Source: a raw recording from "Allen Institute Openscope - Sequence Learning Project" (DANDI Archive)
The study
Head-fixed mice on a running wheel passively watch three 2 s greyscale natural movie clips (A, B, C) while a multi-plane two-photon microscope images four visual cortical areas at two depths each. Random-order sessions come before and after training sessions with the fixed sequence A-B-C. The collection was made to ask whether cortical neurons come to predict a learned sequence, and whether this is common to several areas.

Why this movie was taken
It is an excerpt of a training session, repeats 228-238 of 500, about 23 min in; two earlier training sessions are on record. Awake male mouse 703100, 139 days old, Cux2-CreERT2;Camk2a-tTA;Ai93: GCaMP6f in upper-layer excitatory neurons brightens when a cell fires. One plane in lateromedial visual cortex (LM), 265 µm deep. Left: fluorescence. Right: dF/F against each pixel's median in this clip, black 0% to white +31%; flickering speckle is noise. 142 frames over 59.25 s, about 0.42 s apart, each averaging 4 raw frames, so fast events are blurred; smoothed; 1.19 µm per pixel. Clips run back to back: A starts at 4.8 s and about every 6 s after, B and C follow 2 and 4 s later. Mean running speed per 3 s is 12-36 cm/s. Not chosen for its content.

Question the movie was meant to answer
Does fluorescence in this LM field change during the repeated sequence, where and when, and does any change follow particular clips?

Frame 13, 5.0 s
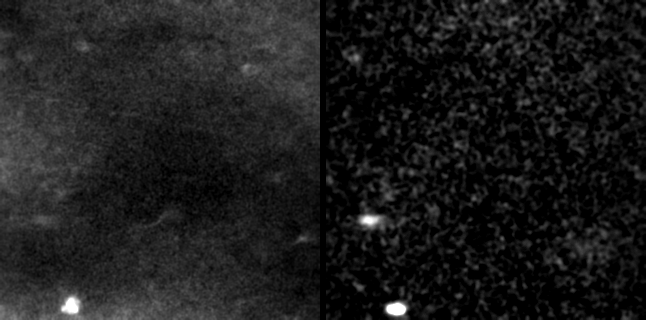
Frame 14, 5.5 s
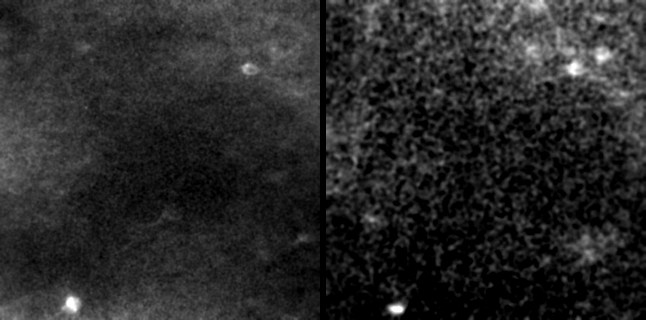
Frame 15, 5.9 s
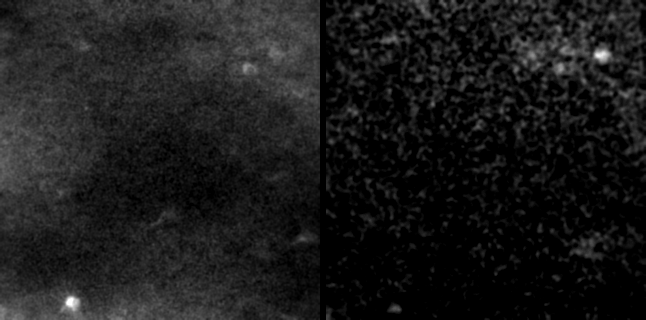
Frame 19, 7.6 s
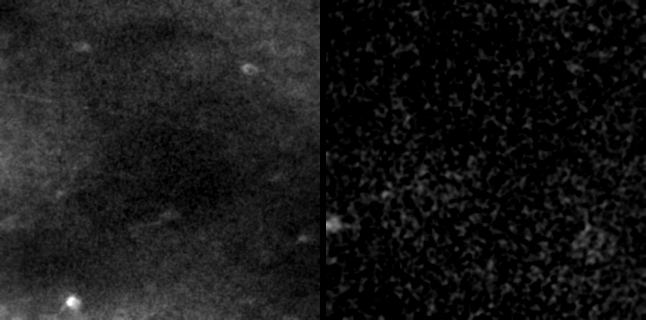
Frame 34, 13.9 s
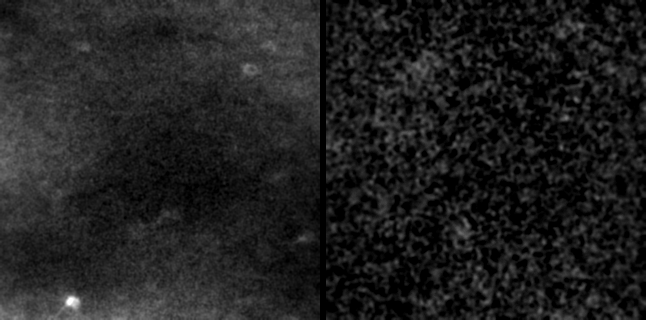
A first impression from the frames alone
Similar multi-cell succession around two clip A onsets five repeats apart. Seen: at 5.0 s and again at 34.9 s (0.1-0.2 s into A), a compact site far from the ringed cell and the source beside the bright body were strong, and an upper site on the same far side was active (faint at 5.0 s, clear at 34.9 s). At least some of these sites had begun before A. One frame later in both episodes (5.5 and 35.3 s), the ringed cell fired and neuropil gave its two largest rises. The field-edge site then lit late in A (6.7 s; 36.1-37.0 s), and the ringed cell was active again early in B (7.1 s; 37.0-37.4 s). The ringed cell did not fire clearly at the other A onsets, so these elements tend to occur together rather than each independently following A. Inference: an ensemble that starts around the C-to-A change and runs through A in some network states. The mouse ran slowly (about 12-14 cm/s) both times. The match is incomplete: the neighbouring soma and the branching patch were active only in the first episode, and the corner patch only in the second. Sites were matched by position on contact sheets, after seeing the data.

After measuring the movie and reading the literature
Movie-timed cells skip repeats, then fire together
In one mouse watching the same short film clips again and again, five small sites in visual cortex lit up in nearly the same order on two of nine repeats; most are tied to a moment of the film, and why they joined on the same two repeats is not settled.

What is seen. In one mouse and one 59 s excerpt, five sites in LM were active at the same two of nine A onsets, 30 s apart. The far site and the source beside the brightest body rose late in clip C and peaked around the start of A; an upper site joined them, weakly the first time. One averaged frame later the ringed cell fired and neuropil gave its two largest rises; the edge site followed late in A and the ringed cell returned early in B. At the other seven onsets zero or one of the five was active. Far, ring and source are the same sites to about a pixel, and motion, focus and display do not explain them. The observation is confirmed. Order finer than 0.42 s is not resolved.

What speaks against an ensemble. In the same field four days earlier the same five sites show no joint excess (p=0.41). There the far site was active at three of ten A onsets and the ringed cell followed at none. The slow-running link fails: p=0.10 after controlling clip phase, with opposite sign in the earlier session. The pair statistic depends on counting: p 0.003-0.012 for active bins, 0.98 to 0.02 for event onsets, 0.15 for traces, and weakens when most single sites are dropped or repeats are centred elsewhere.

What is supported. Four of five sites are locked to a moment of the film in this movie, and source and far keep the same C-to-A moment in the earlier session; neuropil rises early in A in both. So the order comes largely from clip timing. The source needs neither C before nor A after in the random session; far and ring could not be tested there.

What is open. Repeat totals vary more than shuffled in four of four movies at the higher threshold, which fits shared responsiveness, but only marginally in this field. The repeat with most active ROIs (11 against 9) included none of the five sites, so a field-wide gain is not enough. I put shared responsiveness at about even odds, chance at about a third, and a stored chain at a tenth. The cause is untested.

Literature. The nearest paper opened, PMC8397750, reports sparse episodes at fixed movie times with varying, shared gain in V1. What is left here is one LM example on two repeats. No paper from this dataset was found. All 500 repeats with pupil and running would decide.

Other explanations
(a) Chance coincidence of sparse clip-tuned cells (about 35%). For: onset-counted p up to 0.98, trace p=0.15, shared-cell p=0.18; no joint excess of the same sites in the earlier session; no pair excess there (p 0.31-1.0) or in PM (0.26-0.94). Against: active-bin p 0.003-0.012; five-site variance ratio 4.12, p<0.001, but those sites were chosen for this match.

(b) Stored ensemble or chain begun at the C-to-A change, run in some network states, as the first reader inferred (about 10%). For: 5 of 5 sites twice; a specific subset rather than the whole field. Against: in the earlier session far was active at 3 of 10 A onsets (0.8, 30.8, 42.9 s) and the ringed cell followed at 0 of 3. A chain formed only after that session is not excluded.

(c) Motion, focus, saturation (about 2%). Against: checks. The source's size is unreliable next to saturated pixels.

(d) Prediction of A from C (about 3%). For the source only: in the random session 0.71 at one of two B-to-A changes (0.08 at the other), 0.18 and 0.40 at two C-to-grey changes, 0.57, -0.01, 0.24 at three C-to-A changes, so neither C before nor A after is required. Far and ring untested: no clear events, and registration is poorer (r=0.61).

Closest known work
Nearest opened: PMC8397750 (passages read). Mouse V1, repeated natural movie. Same: sparse activity episodes at fixed movie times, shared across neurons, gain varying between trials. Different: V1, weeks, one clip; here LM, a trained A-B-C sequence. Left as new: one example in LM in one mouse, two repeats.

PMC8967903 (passages read): running effects in six areas including LM, with many positively and negatively correlated cells in all. It does not examine coactive episodes, and no running effect is established here.

PMC4534383 (not opened; abstract): shared gain and offset explain correlated variability.
PMC8376248 (not opened; abstract): layer 2/3 ensembles lasting weeks; the rival reading.
PMC10849505 (not opened; abstract): V1 sequence learning with activity at omitted stimuli.

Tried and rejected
Motion or focus: rejected.
Different cells in the two episodes: rejected for far, ring, source; edge consistent but cut; upper weak in the first.
Slow running: rho -0.40 (one-sided p 0.04) does not survive phase control (two-sided p 0.10) and reverses sign in the earlier session; neuropil shows no negative relation, lower-field mean rho +0.53.
Fixed chain: ringed cell followed far 0 of 3 times.
C-then-A prediction: rejected for the source only.
Centring on B: p 0.84-1.0; on C: 0.03-0.85; the match depends on the window around A.
Calibration of the pair test: null in the earlier session and PM, p<0.001 in AM at 40.8 and 52.8 s, where rising activity contributes.
Raw-data processing: four-frame averaging (0.42 s) cannot create matching sites 30 s apart, but it blurs order: sites one frame apart cannot be ordered reliably, and indicator rise time is unknown. dF/F against the clip median and smoothing do not create compact sites seen in the left panel. Choosing a 59 s excerpt of a 500-repeat session could make a rare coincidence look notable, or hide how common it is.

